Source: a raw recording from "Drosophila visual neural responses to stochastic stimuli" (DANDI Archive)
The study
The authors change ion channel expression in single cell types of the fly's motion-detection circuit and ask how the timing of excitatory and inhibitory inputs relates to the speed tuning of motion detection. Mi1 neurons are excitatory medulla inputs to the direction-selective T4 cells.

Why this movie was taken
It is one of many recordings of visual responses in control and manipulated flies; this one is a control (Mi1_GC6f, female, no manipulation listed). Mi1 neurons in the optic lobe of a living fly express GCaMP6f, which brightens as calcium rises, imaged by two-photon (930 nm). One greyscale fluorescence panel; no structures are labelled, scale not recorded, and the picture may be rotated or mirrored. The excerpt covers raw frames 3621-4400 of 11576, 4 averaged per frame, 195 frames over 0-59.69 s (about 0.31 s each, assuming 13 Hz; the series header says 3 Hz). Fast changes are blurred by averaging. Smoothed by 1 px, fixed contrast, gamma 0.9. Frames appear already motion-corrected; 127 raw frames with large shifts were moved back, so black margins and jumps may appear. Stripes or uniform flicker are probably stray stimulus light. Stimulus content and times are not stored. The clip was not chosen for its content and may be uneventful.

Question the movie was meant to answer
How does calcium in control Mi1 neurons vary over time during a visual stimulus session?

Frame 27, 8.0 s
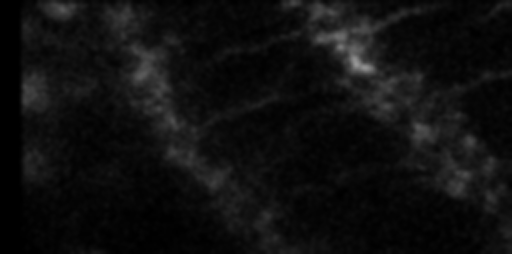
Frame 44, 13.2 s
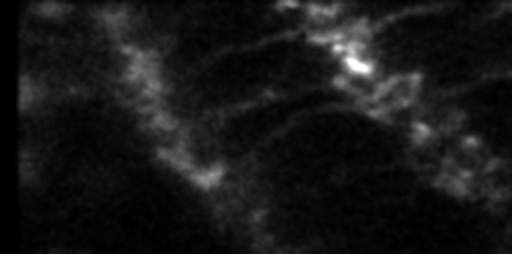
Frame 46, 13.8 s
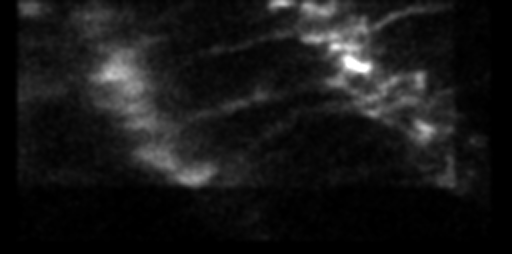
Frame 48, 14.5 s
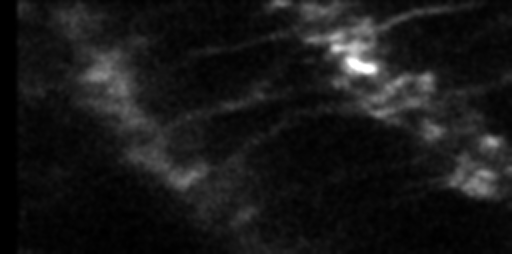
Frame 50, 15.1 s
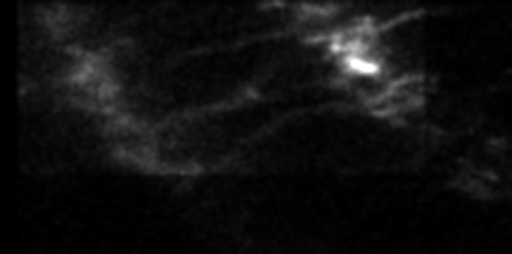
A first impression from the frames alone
Brief calcium rises in other columns cluster around the moment the strongly driven cells switch off. Seen in frames: when the persistent arbor falls at 37.6 and 47.7 s, the rest of the array brightens and then dims within about 1 s. At 47.7 s the lattice and far cluster are bright while the arbor is already dimming. The notes also record smaller gains near the other four falls: both bands at 7.4 s, the first band at 18.2 s, several columns at 28.9 s and a partial recovery at 58.2 s. The summary said not every transition has such a rise, but read together every fall has one within about -0.3 to +1.2 s. The early ones are contaminated by movement, and the 58.2 s one only regains its earlier level. Established knowledge: Mi1 is an ON cell with an antagonistic surround. Inference: columns whose centres lie off the lit area could be disinhibited when light leaves their surround, which would give an apparent OFF response in an ON pathway. Chance alignment with frequent fluctuations is the main alternative.

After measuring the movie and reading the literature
No proven link between brief rises and switch-off
In a fly's visual brain, one group of cells brightens for about five seconds in every ten, and clear brief brightenings of neighbouring cells meet two of its six switch-offs, which is not enough to show that they are linked.

The decisive test, alignment to stimulus times, cannot be run: none are stored. What follows rests on six switch-offs in one fly.

Mi1 cells carry brightness increases to the fly's motion detectors. The first reader proposed that when one strongly active arbor dims, its neighbours briefly brighten through release from surround inhibition.

At 2 of 6 falls the rise is plain. Around 37.5 and 48.0 s the lattice, far cluster and first band brighten together, with gains at least about four times those of tissue-free background. At 48.0 s the arbor itself first rises slightly.

Clustering at every fall is not shown. The arbor follows a 10.0 s cycle, with falls at 7.6, 17.6, 27.6, 37.6, 47.6 and 57.6 s. The combined gain of the other regions is 0.61 and 0.41 at the fourth and fifth and between -0.08 and 0.16 at the rest, p about 0.7. Gains above 15% occur in the same window at 57-67% of arbitrary moments.

Some measurements lean the other way. Neighbours also dim after each fall, which hides gains. With that removed, gains are above zero at five of six falls, but still not significant (p = 0.23-0.27; last three falls 0.06-0.21). Weighting peaks by size after frame 90 gives p = 0.04, one of many uncorrected variants. The reader's listed times give p as low as 0.004, but four of them are times of the gains, so that test is circular. I therefore lowered the chance explanation to about 65%.

The mechanism predicts the wrong sign. Disinhibited neighbours should be quieter while the arbor is on. Lattice and both parts of the first band are brighter then in 6 of 6 cycles, the far cluster in 5 of 6. A weak surround beneath shared drive is not excluded.

Of five other movies, three have a clear 10 s cycle. Among those, one slowpoke fly shows an excess at falls (p = 0.02, uncorrected) and two do not. That fly also has columns nearly half a cycle out of step. The recurrence suggests a stimulus schedule; this is inference.

The source paper could not be opened. The nearest paper opened reports that Mi1 calcium holds a plateau during light and returns to baseline afterwards, which fits the arbor. Random full-field flicker, used on Mi1 elsewhere, is a plausible but untested origin of the shared fluctuations.

Averaging and motion correction would not create the two transients, but a 60 s excerpt with six events could create apparent clustering. Verdict: two genuine transients at switch-offs, no demonstrated clustering, cause untested, and surround disinhibition unsupported.

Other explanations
1. A stimulus event at some boundaries, about 23%. FOR: 37.5 and 48.0 s are array-wide, brief and on the boundary; evidence against chance listed from a check. AGAINST: at 17.6, 27.6 and 57.6 s raw composite gains are -0.07, 0.00, -0.08. Rises show as much raw gain as falls (0.32 against 0.17). Untestable without stimulus times.
2. Surround disinhibition (first reader), about 7%. FOR: Mi1's antagonistic surround is established knowledge; 2 of 6 falls fit. AGAINST: neighbours should be held down while the arbor is on, but they are brighter: lattice on/off 1.12-1.56, lower band 1.24-1.50, upper band 1.09-1.30, each 6 of 6 cycles; far cluster 5 of 6, 0.88 in the other. Correlation with the arbor is +0.23 to +0.59. This does not exclude a weak surround beneath shared drive.
3. Stray light, bleed-through or focus motion, about 5%. AGAINST: background gains are 0.006-0.009, a quarter or less of the four regions' gains, and the arbor is lower at 37.5 s. FOR: background does rise at both events, and motion contaminates the first three falls.

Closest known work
Nearest, opened (passages): PMC13211874. Same: GCaMP6f in Mi1, two-photon, a transient then sustained plateau at light on and return to baseline at light off, fast ON and slow OFF receptive-field parts. Differs: full-field flashes; the passages report no rise in other columns at light off, and only suggest that C2 could build surrounds. Left as new: nothing established; only the unproven coincidence at 2 of 6 falls.
PMC6823504 (opened, passages): Mi1 at about 13 Hz under full-field stochastic flicker, which could give shared fluctuations; voltage and glutamate sensors, no 10 s cycle in the passages.
PMC8371135 (opened, passages): CT1 responds to ON bars around its OFF centre, the same idea with polarity reversed; OFF pathway, not Mi1.
PMC11450186 (opened, passages): luminance gain control in medulla neurons; no Mi1 OFF response in the passages.
PMC10168698 (abstract only): walking changes activity brain-wide, a possible source of shared fluctuations.

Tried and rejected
CORRECTION to my first version: I had called two of the reader's times late falls. The reader gives 7.4, 18.2, 28.9 and 58.2 s as times of gains near falls, so tests using them are circular by construction; fitted falls are the fair test.
Whole-frame registration failed on the first band and far cluster before about frame 90; regions were tracked separately. Soma tracking jumped onto the band in mid-clip, so soma values there are not used. On/off-corrected, last-three-falls, three-region, random-time and phase-shift variants were run. Switch-ons were tested as a control: raw p = 0.05-0.27, and with correction 0.28-0.91, so falls are not special in raw data. Phase mapping found no opposed columns in the main movie after frame 92; rec_15982940 has columns nearly half a cycle out of step.
PROCESSING: 4-frame averaging fixes timing only to 0.31 s, so whether the rise precedes the fall cannot be ordered more finely. Frames moved back with black margins affect the first three falls. Display clipping (at most 0.1% of pixels) may flatten the arbor's plateau. None of these would create the two transients, but taking 60 s (780 of 11576 raw frames) leaves only six events and could create apparent clustering.

